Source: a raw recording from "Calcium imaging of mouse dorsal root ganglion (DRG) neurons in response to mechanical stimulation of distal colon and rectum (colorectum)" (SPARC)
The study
The authors remove the mouse colorectum with its nerves and DRGs attached, keep it in warm Krebs solution, and record which ganglion neurons respond to mechanical, osmotic and inflammatory stimuli in the colorectum, and where those neurons lie.

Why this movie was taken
It is one of many routine recordings across ganglia and animals, not chosen for what it shows, and may be uneventful. It shows an L1 DRG from a female mouse (29.7 weeks, saline group). VGLUT2 sensory neurons express GCaMP6f (brighter when calcium rises); only a small share serve the colon. The stimulus, read from the file name, is probably graded colorectal distension (15 to 60 mmHg); onset times are not recorded. Top: widefield fluorescence, reduced in size. Bottom: same field, aligned, showing each spot's rise over baseline relative to its surroundings (black none, white 4%), lightly smoothed. It hides field-wide changes; movement, focus shifts or debris can light it up, and rings or crescents are probably dust. 175 frames, one in 12 of 2100 kept, span about 35 s (timed from this mouse's other recordings); brief events can be missed. Scale unknown.

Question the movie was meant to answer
Do any neurons in this ganglion change their calcium signal during the stimulus, and if so, which, when and where?

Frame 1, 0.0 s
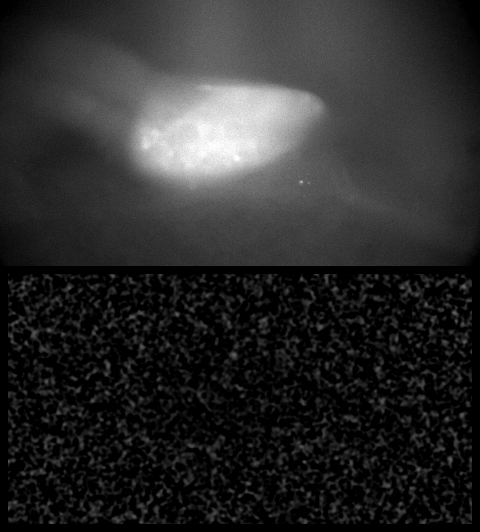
The L1 dorsal root ganglion holds the cell bodies of sensory neurons whose peripheral axons reach skin, muscle and viscera and whose central axons enter the spinal cord. Here it is the bright, tapering body, and the fainter bands running to its blunt end and past its tapered end are probably spinal nerve and dorsal root. Most of its glow is resting GCaMP6f fluorescence from overlapping VGLUT2 neurons, many out of focus. A few rounded somata stand out, mainly toward the blunter end; their brightness could reflect higher expression, higher resting calcium or a position nearer the focal plane, so it does not show that they are firing.

If the colorectum is distended, stretch should open mechanically gated channels in afferent endings in its wall. Spikes would then travel to the ganglion and open voltage-gated calcium channels in the soma, brightening GCaMP6f within a fraction of a second and fading over one to two seconds (PMC6513768). L1 colonic afferents run in the splanchnic nerves, and many respond only to strong stretch (PMC6288476), so few cells or none may respond.

The ganglion is mostly quiet, but one compact spot just inside its long upper margin already stands above the fine noise of the rise map. A neuron there may be active as the recording opens; one frame cannot show it.

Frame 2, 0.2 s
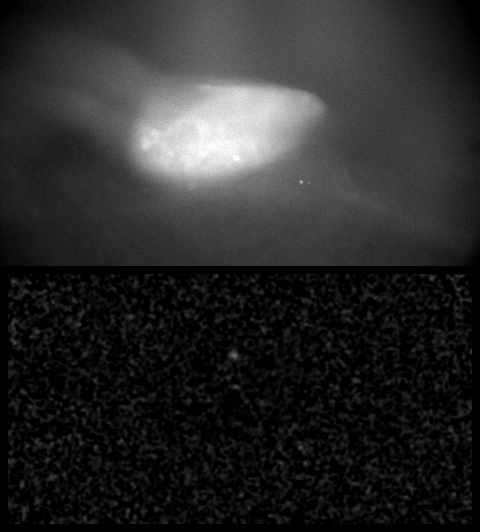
One neuron just inside the ganglion's long upper margin is probably holding raised calcium. Its compact, soma-sized spot, already present at 0.0 s, is now clear in the rise map, and the soma glows about 2% brighter against its immediate surroundings than it does once the signal has gone. That is a small rise, well below the map's 4% ceiling, as expected if a few spikes have let calcium in through voltage-gated channels, or if a cell below the focal plane is diluted by its neighbours' glow.

Movement is a weak explanation, because the ganglion is almost still at this point and the rest of the same bright margin does not light up. The start of the rise was not captured, so it cannot be linked to distension.

A fainter, flatter mark deeper in the ganglion lies on the rim of a round dim disc, probably the shadow of dust on the optics, so it is not a candidate cell. The conspicuous bright somata show no matching rise, so their resting glow still says nothing about firing.

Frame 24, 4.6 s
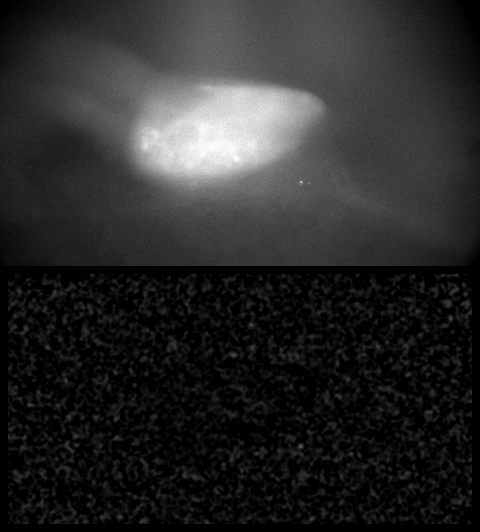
The neuron just inside the long upper margin keeps raised calcium for most of this interval, and the level falls unevenly. Its spot stays in one place and is strong to about 1.6 s, dips at about 2.4 s, recovers at 2.8 to 3.2 s, and is weaker but still above noise at 4.6 s. A soma loaded once and left to clear should fall smoothly, and GCaMP6f in these somata usually recovers within one to two seconds of a spike (PMC6513768). A rise lasting more than four seconds with a second hump therefore suggests that the cell kept firing at a low, falling rate, each spike adding calcium before pumps, exchangers and internal stores removed the last load.

Settling of the tissue is unlikely, because the ganglion barely moves until after 4 s, when the signal has already lost about half its height, and other points along the same margin stay flat. The onset was not captured, so the firing could be spontaneous, left over from handling, or driven by a stimulus already under way.

The bright somata at the blunter end show no matching rise. One active cell gives no sign of a recruited group of stretch-sensitive afferents.

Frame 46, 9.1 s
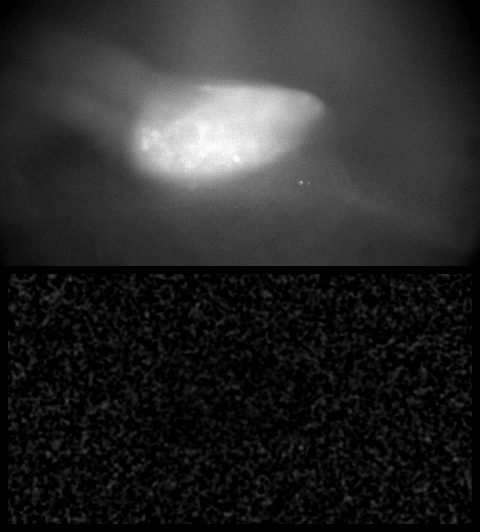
The neuron at the long upper margin fires again before it falls silent. Its signal sinks close to noise at about 5.2 to 5.4 s, climbs to nearly its earlier height at 6.0 to 6.2 s and fades through 6.8 s, reaching noise level by about 8.5 s. This rise is seen in several successive frames, at the same place, and in the fluorescence itself as about 2% over the surroundings. A climb over about half a second and a fall over one to two seconds is what GCaMP6f shows when a small burst of spikes loads a soma that then clears its calcium. The repeat makes a live neuron much likelier than a settling edge. The ganglion does drift slightly from about 4.4 s, but neighbouring points on the margin do not rise with it.

No other soma joins in, and the bright cells at the blunter end keep their resting glow. Irregular firing in one cell that then stops could be spontaneous, or could come from an afferent of any target tissue; without an onset time it cannot be tied to distension.

A second persistent spot lies outside the ganglion on one of a pair of sharp bright specks. The specks move with the tissue and slowly dim over the recording, so they are probably small bright particles stuck to it, not neurons.

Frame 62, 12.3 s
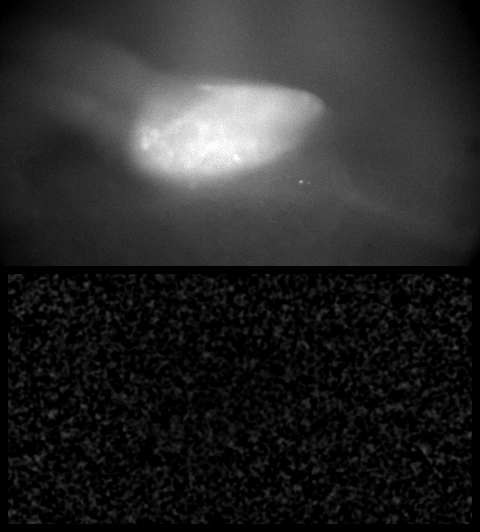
The ganglion stays quiet from 9.1 to 12.3 s. No soma-sized spot rises out of the noise over it and persists, and the candidate neuron at the long upper margin does not fire again detectably. At about 11.0 s the whole tissue makes a small jump, yet no spot appears at that margin, which weakens movement as the source of the cell's earlier signal. The rise map is, if anything, less noisy over the bright ganglion than around it, so a modest local rise in a neuron near focus should have stood out. GCaMP6f normally stays raised for longer than the gaps between these frames, so a clear response in such a cell is unlikely to have been missed. A very small transient, or firing in a deep soma diluted by the glow of its neighbours, could still escape.

The bright somata at the blunter end hold their resting glow, which increasingly suggests high indicator expression or good focus rather than changing activity. The silence fits an unstretched colorectum, but also a ganglion with few colonic afferents or pressure still below their thresholds.

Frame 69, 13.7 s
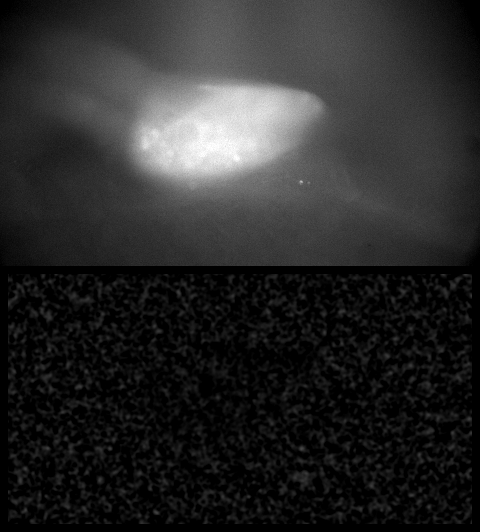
No neuron in the ganglion switches on between 12.3 and 13.7 s. The rise map over it stays at its low noise level, the candidate at the long upper margin remains silent, and the bright somata at the blunter end hold their resting glow. Any colonic afferents here are therefore either not being driven or firing too little to raise somatic calcium detectably.

The only signal that persists is a faint, diffuse patch, visible from about 12.7 s to 13.7 s, and it lies outside the ganglion, beyond the pair of bright specks. Sensory somata are packed inside the ganglion, so this is probably not a neuron's response. Slightly shifting tissue or drifting out-of-focus material is likelier, because in such dim surroundings a tiny change in light becomes a visible percentage rise. A stray neuron or nerve fibre cannot be strictly excluded, but no cell is resolved there. Nothing here marks the start of distension.

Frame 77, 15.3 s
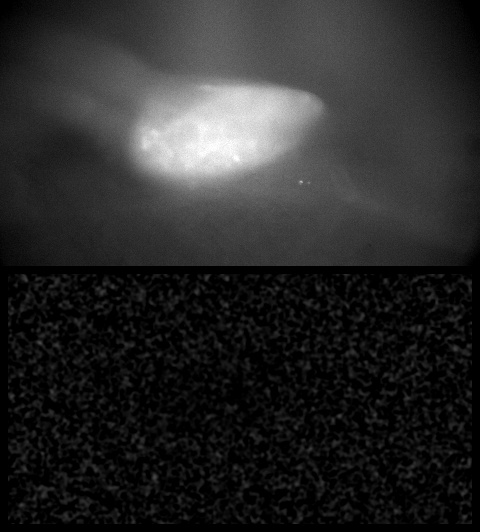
The ganglion's neurons stay quiet from 13.7 to 15.3 s. No soma-sized rise persists over the ganglion, the candidate at the long upper margin stays at noise level, and the bright somata at the blunter end show no local rise. Faint flecks along the ganglion's margins around 14.7 s are gone by 15.1 s. They are no larger than the usual flicker, and a slight tissue movement at these steep bright edges would explain them better than brief firing.

The diffuse patch outside the ganglion lingers to 13.9 s and is lost in noise by 14.3 s. Its fading fits passing out-of-focus material or a small tissue shift, and gives no reason to read it as a neuron.

Any distension under way is therefore not driving a detectable local calcium rise in these somata. A faint response in a deep cell, or a uniform rise across the ganglion, would not show in this map.

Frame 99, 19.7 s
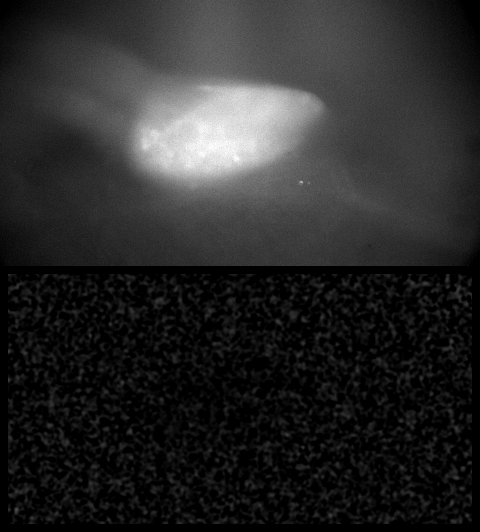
The ganglion's neurons remain quiet from 15.3 to 19.7 s. No soma-sized rise appears over the ganglion and lasts beyond a single sampled frame, although the tissue jolts several times between about 16 and 18 s. The candidate at the long upper margin stays at noise level more than ten seconds after its signal faded, and the bright somata at the blunter end keep the same resting glow.

This silence says most about sustained firing. An afferent that keeps firing while distension is held would keep somatic calcium up across many of these frames, and no near-focus neuron shows that plateau. L1 afferents need not behave that way, however. Among splanchnic afferents, mesenteric endings often adapt quickly and have thresholds in the noxious range (PMC6288476), and colorectal afferents near threshold fire only a few spikes during seconds of stimulation (PMC6513768). Small responses of that kind could be lost in the noise, as could deep somata.

Either the colorectum is not yet stretched enough, or the visible neurons mostly serve other targets. The frames cannot separate these.

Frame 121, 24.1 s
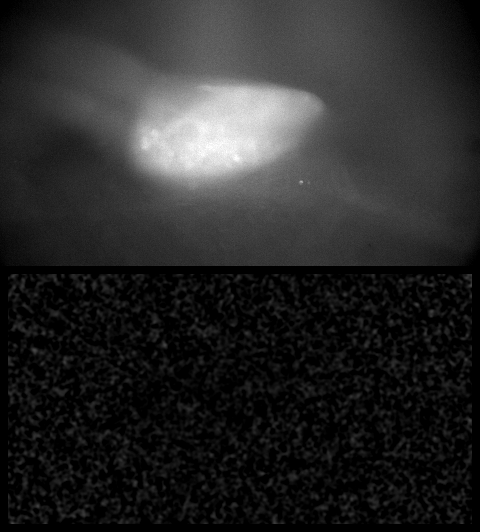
The ganglion's neurons stay quiet from 19.7 to 24.1 s. The rise map over the ganglion holds only fine flicker that changes from frame to frame, no soma-sized spot persists, and the candidate neuron at the long upper margin does not become active again. The bright somata at the blunter end keep the same resting glow.

That cell's uneven, repeated signal during the first seven seconds, followed by some fifteen seconds of silence, looks like a bout of firing that ended rather than a steady pacemaker. It may have been spontaneous, provoked by handling, or driven by something that then stopped; its quiet now does not choose between these.

If pressure is being stepped up, no step in this interval has recruited a detectable afferent here. In other preparations, high-threshold colonic afferents respond only to distension in the noxious range, above about 40 mmHg (PMC6288476), so a later response is still possible. Without onset times, this silence cannot be assigned to any pressure.

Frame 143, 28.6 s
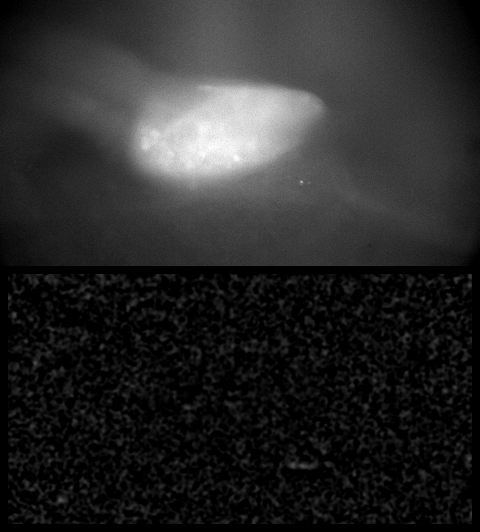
The ganglion's neurons stay quiet from 24.1 to 28.6 s. The rise map over the ganglion shows only changing flicker, the candidate at the long upper margin does not reactivate, and the bright somata at the blunter end keep their resting glow. Faint flecks near the middle of the ganglion at 28.6 s are no stronger than this flicker and do not count as firing.

The clearest change lies outside the ganglion, near the pair of bright specks. A flat streak appears there at 26.4 and 27.2 s, is absent at 27.8 s, and returns at 28.6 s as a shallow crescent. A soma loaded with calcium should brighten as a rounded spot in a fixed place and fade smoothly, so small jolts of the tissue or specks are likelier. Such jolts could come from gut movement or inflation, but nothing here shows that, so they cannot serve as a stimulus marker. Slight movement without a matching neuronal response leaves no evidence of recruited colonic afferents.

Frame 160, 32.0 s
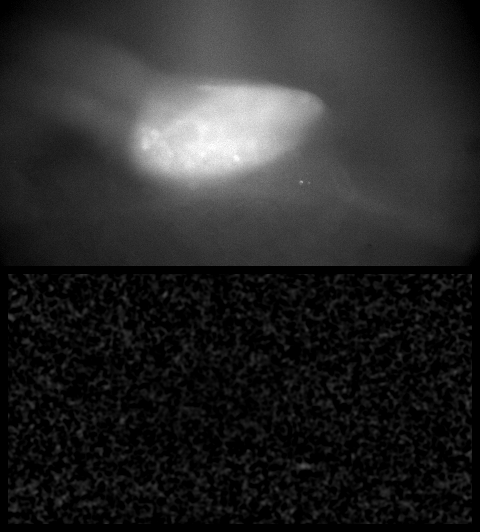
One neuron at the ganglion's blunter end probably fires briefly, the clearest event since the early activity at the long upper margin. A compact spot, slightly smaller than the neighbouring bright somata, lifts out of the noise from about 30.2 s, peaks at 30.6 to 30.8 s at about 2% over its surroundings, is weaker in the same place at 31.4 s and is lost by 32.0 s. GCaMP6f should rise almost at once after a single spike, so a climb spread over about half a second to a second suggests a few spikes adding up, with calcium entering through voltage-gated channels and then being cleared within about a second.

Chance flicker is unlikely, since apart from the upper-margin cell no other place in the ganglion has produced a local rise this strong. Movement is also a weak explanation, because the ganglion is nearly still during the event, and the streak at the specks outside it was strong at 29.2 s without any spot here. A single small event still cannot prove firing.

Nothing is sustained and no neighbours join in, so this does not look like a group response to held distension. It could be spontaneous firing, a brief response to a pressure step, or a neuron serving another target.

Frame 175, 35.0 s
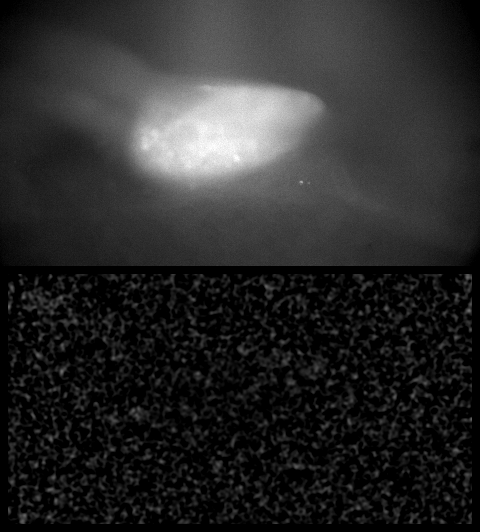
No further ganglion neuron gives a convincing calcium response before the recording ends, and the cell that rose at 30.8 s stays near its resting level. A faint patch emerges from about 34.0 s on the rim of the blunter end, just outside the bright somata and away from the 30.8 s cell, and is clearest at 35.0 s. A neuron at that rim may have begun to fire weakly. However, the tissue twitches at 34.8 s, a steep edge of this kind lights up easily, and with no later frames its decay cannot be checked. Faint diffuse patches near the tapered end at about 33.2 to 33.8 s have no cell-like outline and probably reflect the same sort of movement. The coarser noise across the map at 35.0 s, as at 0.0 s, comes from having fewer frames to average at the ends of the recording, so it says nothing about the tissue.

Across the movie, two cells give plausible but weak signals: one at the upper margin, active on and off for about the first seven seconds, and one at the blunter end, active for about a second around 30.8 s. Neither recruits neighbours, as strongly driven colonic afferents might. That fits L1's small colonic share, high thresholds or no effective distension; deep or field-wide responses remain untested.

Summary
Sensory neurons in the L1 ganglion carry signals from skin, muscle and viscera to the spinal cord. Stretch of the colorectum should open mechanically gated channels in colonic afferent endings. The resulting spikes should let calcium into the soma through voltage-gated channels, brightening GCaMP6f quickly, with recovery over one to two seconds (PMC6513768).

Here almost all of the ganglion stayed silent, but two single cells gave weak signals. A neuron just inside the long upper margin was about 2% brighter than its surroundings from the first frame, fell unevenly with a second hump at about 3 s, rose again at about 6.2 s and reached noise level by about 8.5 s. From then to about 30 s no soma-sized rise over the ganglion persisted, although the tissue jolted slightly at 11 s and between 16 and 18 s. A second neuron, among the bright somata at the blunter end, rose from about 30.2 s, peaked at about 2% at 30.6 to 30.8 s and was gone by 32.0 s. A faint patch on the rim of the blunter end at 34.0 to 35.0 s is probably movement. The bright somata otherwise kept their resting glow.

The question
The movie answers this partly. Two neurons probably changed their calcium signal: one at the upper margin, on and off from before 0.0 s to about 7 s (clear at 0.8, 3.0 and 6.2 s), and one at the blunter end, for about a second around 30.8 s. Both are compact, stay in place and stand well above the noise, while neighbouring tissue stays flat, so movement and chance are weak explanations. Both are small, and neither is proven to be firing. The frames at 9.1, 15.3 and 24.1 s show the prevailing quiet, and strong, sustained firing in near-focus neurons is unlikely. Deep cells, very small transients and field-wide rises could be missed. Because stimulus onset is unknown, neither the signals nor the silence can be assigned to a distension pressure, and neither cell is shown to serve the colon.

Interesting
1. The upper-margin neuron stayed raised for far longer than one spike's calcium signal lasts and rose again at 6.2 s, so it was probably firing at a low, falling rate, spontaneously, from handling or from a stimulus begun earlier. Confidence is moderate that it was active and low on the cause. A second recording of this ganglion at another depth shows a broader rise at the same place in its last seven seconds, but edges move there too, so it may not be the same cell. A longer baseline, all 2,100 frames and block of conduction from the gut would test this.

2. The 30.8 s event could be a few spikes fired spontaneously or at a pressure step. Confidence is moderate that it is a real cell signal and low that it is evoked. Repeated distensions with logged pressure would show whether it recurs at the same step.

3. The round dim discs among the bright somata are probably shadows of dust on the optics, not unlabelled neurons: discs of the same size lie at matching places in other recordings, and their rims flicker when the tissue shifts. The bright somata themselves probably differ in GCaMP6f expression or focus. I am fairly confident of the dust and less so of the cause of the brightness. Focal stacks, high-potassium depolarisation, and later staining for VGLUT2 and a colonic retrograde tracer would test which somata are live and which serve the colon.

